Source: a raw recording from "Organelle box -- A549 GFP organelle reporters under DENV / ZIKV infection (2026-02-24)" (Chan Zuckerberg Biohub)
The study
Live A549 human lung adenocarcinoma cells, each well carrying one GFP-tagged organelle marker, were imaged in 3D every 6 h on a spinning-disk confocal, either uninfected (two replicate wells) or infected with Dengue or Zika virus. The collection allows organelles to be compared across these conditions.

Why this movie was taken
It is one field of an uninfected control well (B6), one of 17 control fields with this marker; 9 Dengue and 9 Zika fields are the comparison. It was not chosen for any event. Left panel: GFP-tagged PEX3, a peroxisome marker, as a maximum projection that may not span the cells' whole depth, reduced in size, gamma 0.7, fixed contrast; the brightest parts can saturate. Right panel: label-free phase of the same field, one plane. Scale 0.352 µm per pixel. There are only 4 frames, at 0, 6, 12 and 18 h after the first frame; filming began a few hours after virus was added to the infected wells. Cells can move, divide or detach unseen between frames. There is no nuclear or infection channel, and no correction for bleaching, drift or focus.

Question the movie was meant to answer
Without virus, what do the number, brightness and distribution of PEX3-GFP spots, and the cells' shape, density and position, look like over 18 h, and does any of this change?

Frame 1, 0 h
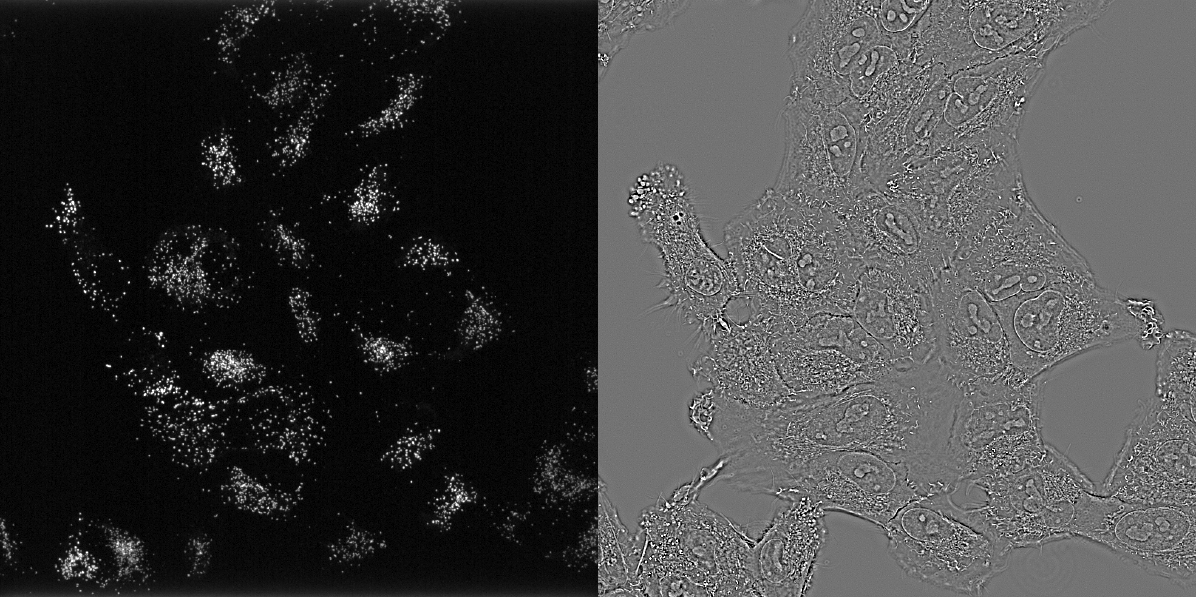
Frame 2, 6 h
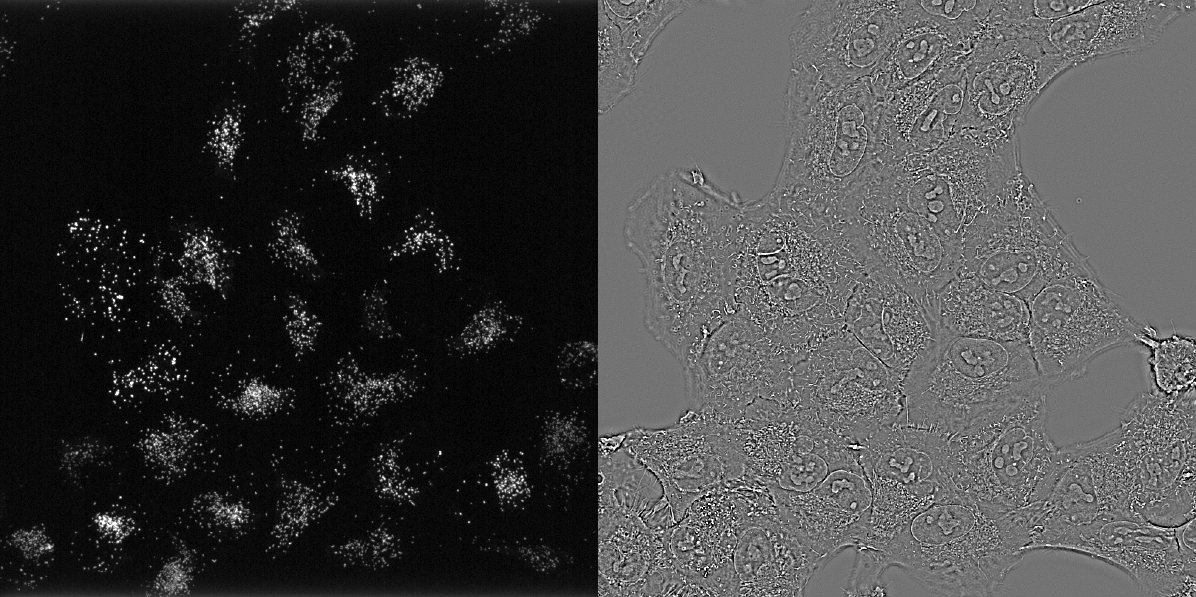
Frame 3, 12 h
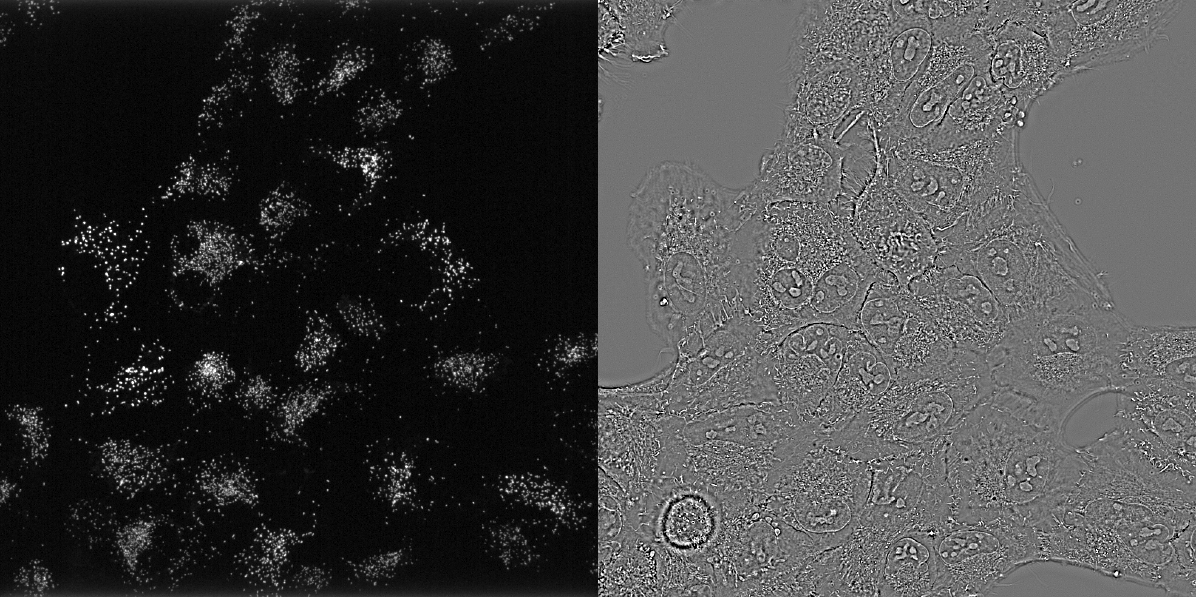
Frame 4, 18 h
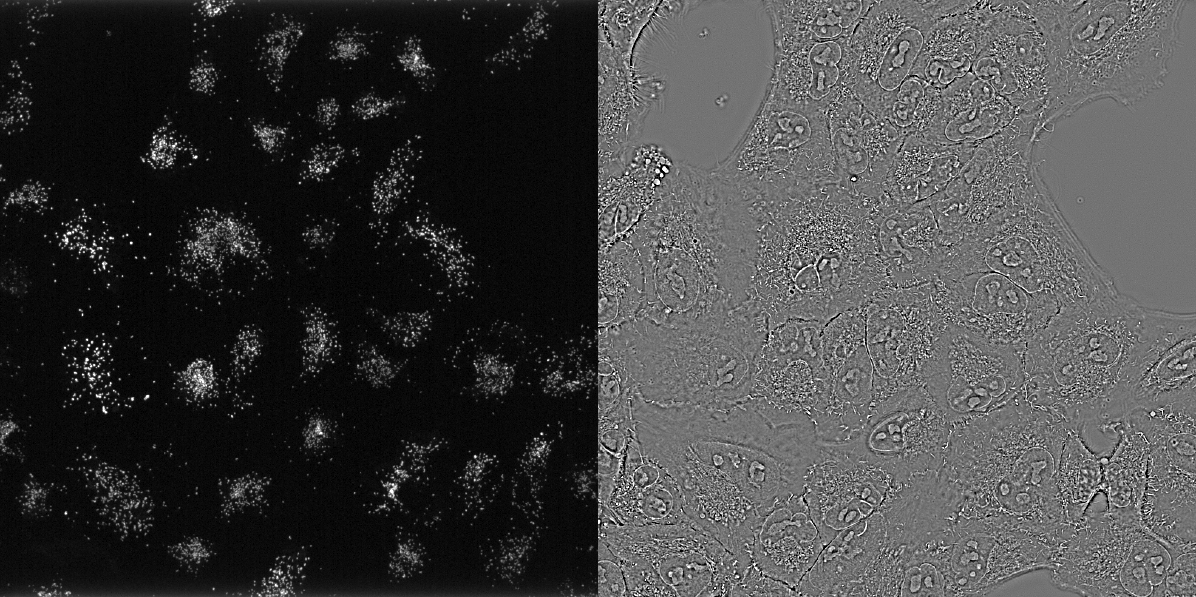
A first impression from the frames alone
Neighbouring cells hold a persistent state of sparse, bright and widely dispersed peroxisomes. The frames show two cells whose PEX3-GFP spots are about 1.6 to 2.3 times as bright as the field's from 6 to 18 h. By eye their spots are also better separated and more scattered, while neighbours pack many dimmer spots beside the nucleus. The notes treat brightness alone; the combination of bright, sparse and dispersed suggests a linked organelle state. Inference: reduced fission or new formation could concentrate a similar amount of PEX3 on fewer peroxisomes, or high reporter expression could load each organelle and disturb its motor attachment or clustering. Two adjacent cells sharing the state for 12 h or more also fits inheritance from one mother. Identity at 0 h is uncertain, and the flatness of these cells may itself spread the spots.

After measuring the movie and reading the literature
Two flat neighbouring cells carry unusually bright peroxisomes
Two touching, flat, uninfected lung cancer cells carry peroxisomes about twice as bright as their neighbours' for at least 12 hours; they hold somewhat more of the fluorescent tag in total, one of the two may also have fewer peroxisomes, and the cause is untested.

The tests that would decide the cause, endogenous peroxisome staining, raw z-stacks and lineage filming, cannot be run on this movie. What follows describes two cells in one control field.

Brightness is real. In 2 of 2 cells the median spot is 1.7 times the field's at 6 h and 2.0-2.4 times at 12 and 18 h. Isolated spots, which crowding should not affect, hold 1.6-2.9 times the integrated intensity. Illumination explains 11-16%. At 0 h the ratio was 1.3 and identity uncertain, so persistence is claimed for 12 h only.

Scatter is real but common, the 78th-88th percentile. Smooth phase texture suggests flat cells, and flat cells spread their spots more.

Sparseness gives a split answer. Against all cells, estimated peroxisome number is ordinary. Against 82 flat, dispersed segments (median 209), B is near normal (181, 203) and A lowish (125, 152; 11th and 24th percentile). Compact neighbours also look fuller because of packing, which hides spots in simulation.

Content is raised: spot-only GFP is at the 90th-94th percentile of all segments. Yet it is only 1.2-1.4 times that of flat, dispersed cells, less than the rise in unit brightness. This counts against content as the sole cause and is why I lowered that reading to about 50%. Among other dispersed segments, brightness goes with total GFP (rho 0.53) and not with fewer spots (rho 0.19), against a general bright-sparse state. Brightness and spread are unrelated over 720 segments, against motor disturbance. Flatness alone is insufficient: 4 of 82 flat, dispersed segments are as bright.

Similar cells occur elsewhere: 12 of 232 dispersed segments over 5 of 5 other movies at a loose gate, 3 of 5 movies at a stricter corrected one. One, in the same well, is visible in all four frames. Inheritance is untested; gated pairing is not significant (15 links against 12.6, p 0.27), although an ungated test was.

Could the data have produced it? Maximum projection can favour flat cells, whose spots all lie in the imaged depth, and the slightly narrower spots agree. Saturation, 8-bit gamma encoding and approximate segmentation limit every number. Averaging is not involved.

There is no source paper. The nearest opened work, PMC4274012, shows reporter heterogeneity kept in daughters; PMC4172262 found PEX3-GFP did not alter peroxisome number in HeLa. What remains new is this instance alone.

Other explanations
1. Fewer peroxisomes each holding more PEX3 (less fission or formation): about 25%, for A more than B. For: A at the 11th/24th percentile of flat, dispersed cells; unit brightness and estimated number anticorrelate (rho -0.43), partly by construction because number is total divided by unit. Against: B ordinary; detected number does not fall with brightness. Saturated or overlapping spots could also lower A's estimate.
2. Optics (flat cells keep spots near the coverslip and inside the projection): about 15% as main cause. For: isolated spots narrower (0.74-0.79 against 0.82-0.84 px), smooth phase. Against: integrated intensity is also raised; most flat cells are ordinary. No z-stack to test it.
3. Uneven illumination: binned medians 0.81-1.30, fitted factor 1.11-1.16 at A/B. Not the main cause, about 2%; a check was run without this correction.
4. High PEX3 disturbing motors or clustering: about 3%. Brightness and spread uncorrelated over 720 segments (rho 0.00).
5. Unresolved clusters: about 5%; not excluded at 0.352 µm per pixel, though isolated spots are not wider.
Lineage (separate question, may combine with any): no division filmed. Ungated bright-neighbour links 24 against 8.8 (p 0.0005), but split cells can produce them; distance-gated 15 against 12.6, p 0.27. Not supported, not excluded.

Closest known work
Nearest: PMC4274012 (passages opened): clonal human cells show strong heterogeneity of reporter level, and stable reporters are passed to daughters at similar levels. Same: unequal reporter content. Differs: not an organelle marker; lineages filmed.
PMC4172262 (passages opened): exogenous PEX3-GFP had no effect on peroxisome number in HeLa (text citing its Fig. S3, not seen). Fits B; A leans the other way.
PMC12238565 (passages opened): high Pex3 clusters peroxisomes with lipid droplets in yeast, similar effects in Drosophila. Opposite to dispersal.
PMC7001505 (passages opened): Miro loss gives smaller, more numerous peroxisomes with unchanged distribution; knockout.
PMC5888202 (passages opened): peroxisome-targeted MIRO1 moves peroxisomes to the periphery in COS-7.
PMC2633614 (passages opened): peroxisomes shared evenly at mitosis.
PMC4046565 (passages opened): cell-to-cell variation in peroxisome number, in yeast.
PMC11440938 (passages opened): cell size and shape confound organelle-position measures.
Left as new: only this instance, two touching A549 cells with bright, scattered PEX3-GFP spots for 12 h.

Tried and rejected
Crowding as the cause of dim neighbours: rejected for brightness, but it hides spots (100 simulated give 78 detected at 11 µm spread, 51 at 6 µm), adding to the sparse look. Uneven illumination: real, small here. Nearest-neighbour brightness correlation: significant in 1 of 4 frames here (frame 4, 0.55, p 0.002), 0 of 12 other control frames, 1 of 4 Dengue and 3 of 4 Zika frames; uncorrected for illumination and multiple testing. Bright-link excess disappears with a distance gate. A link of brightness to spread or spot density over all segments: none. Matched comparison of number and total GFP weakened my own first reading. Segmentation splits A at 0 and 6 h, so cell-level percentiles are used at 12 and 18 h only. 10 literature queries found no report of this pairing.

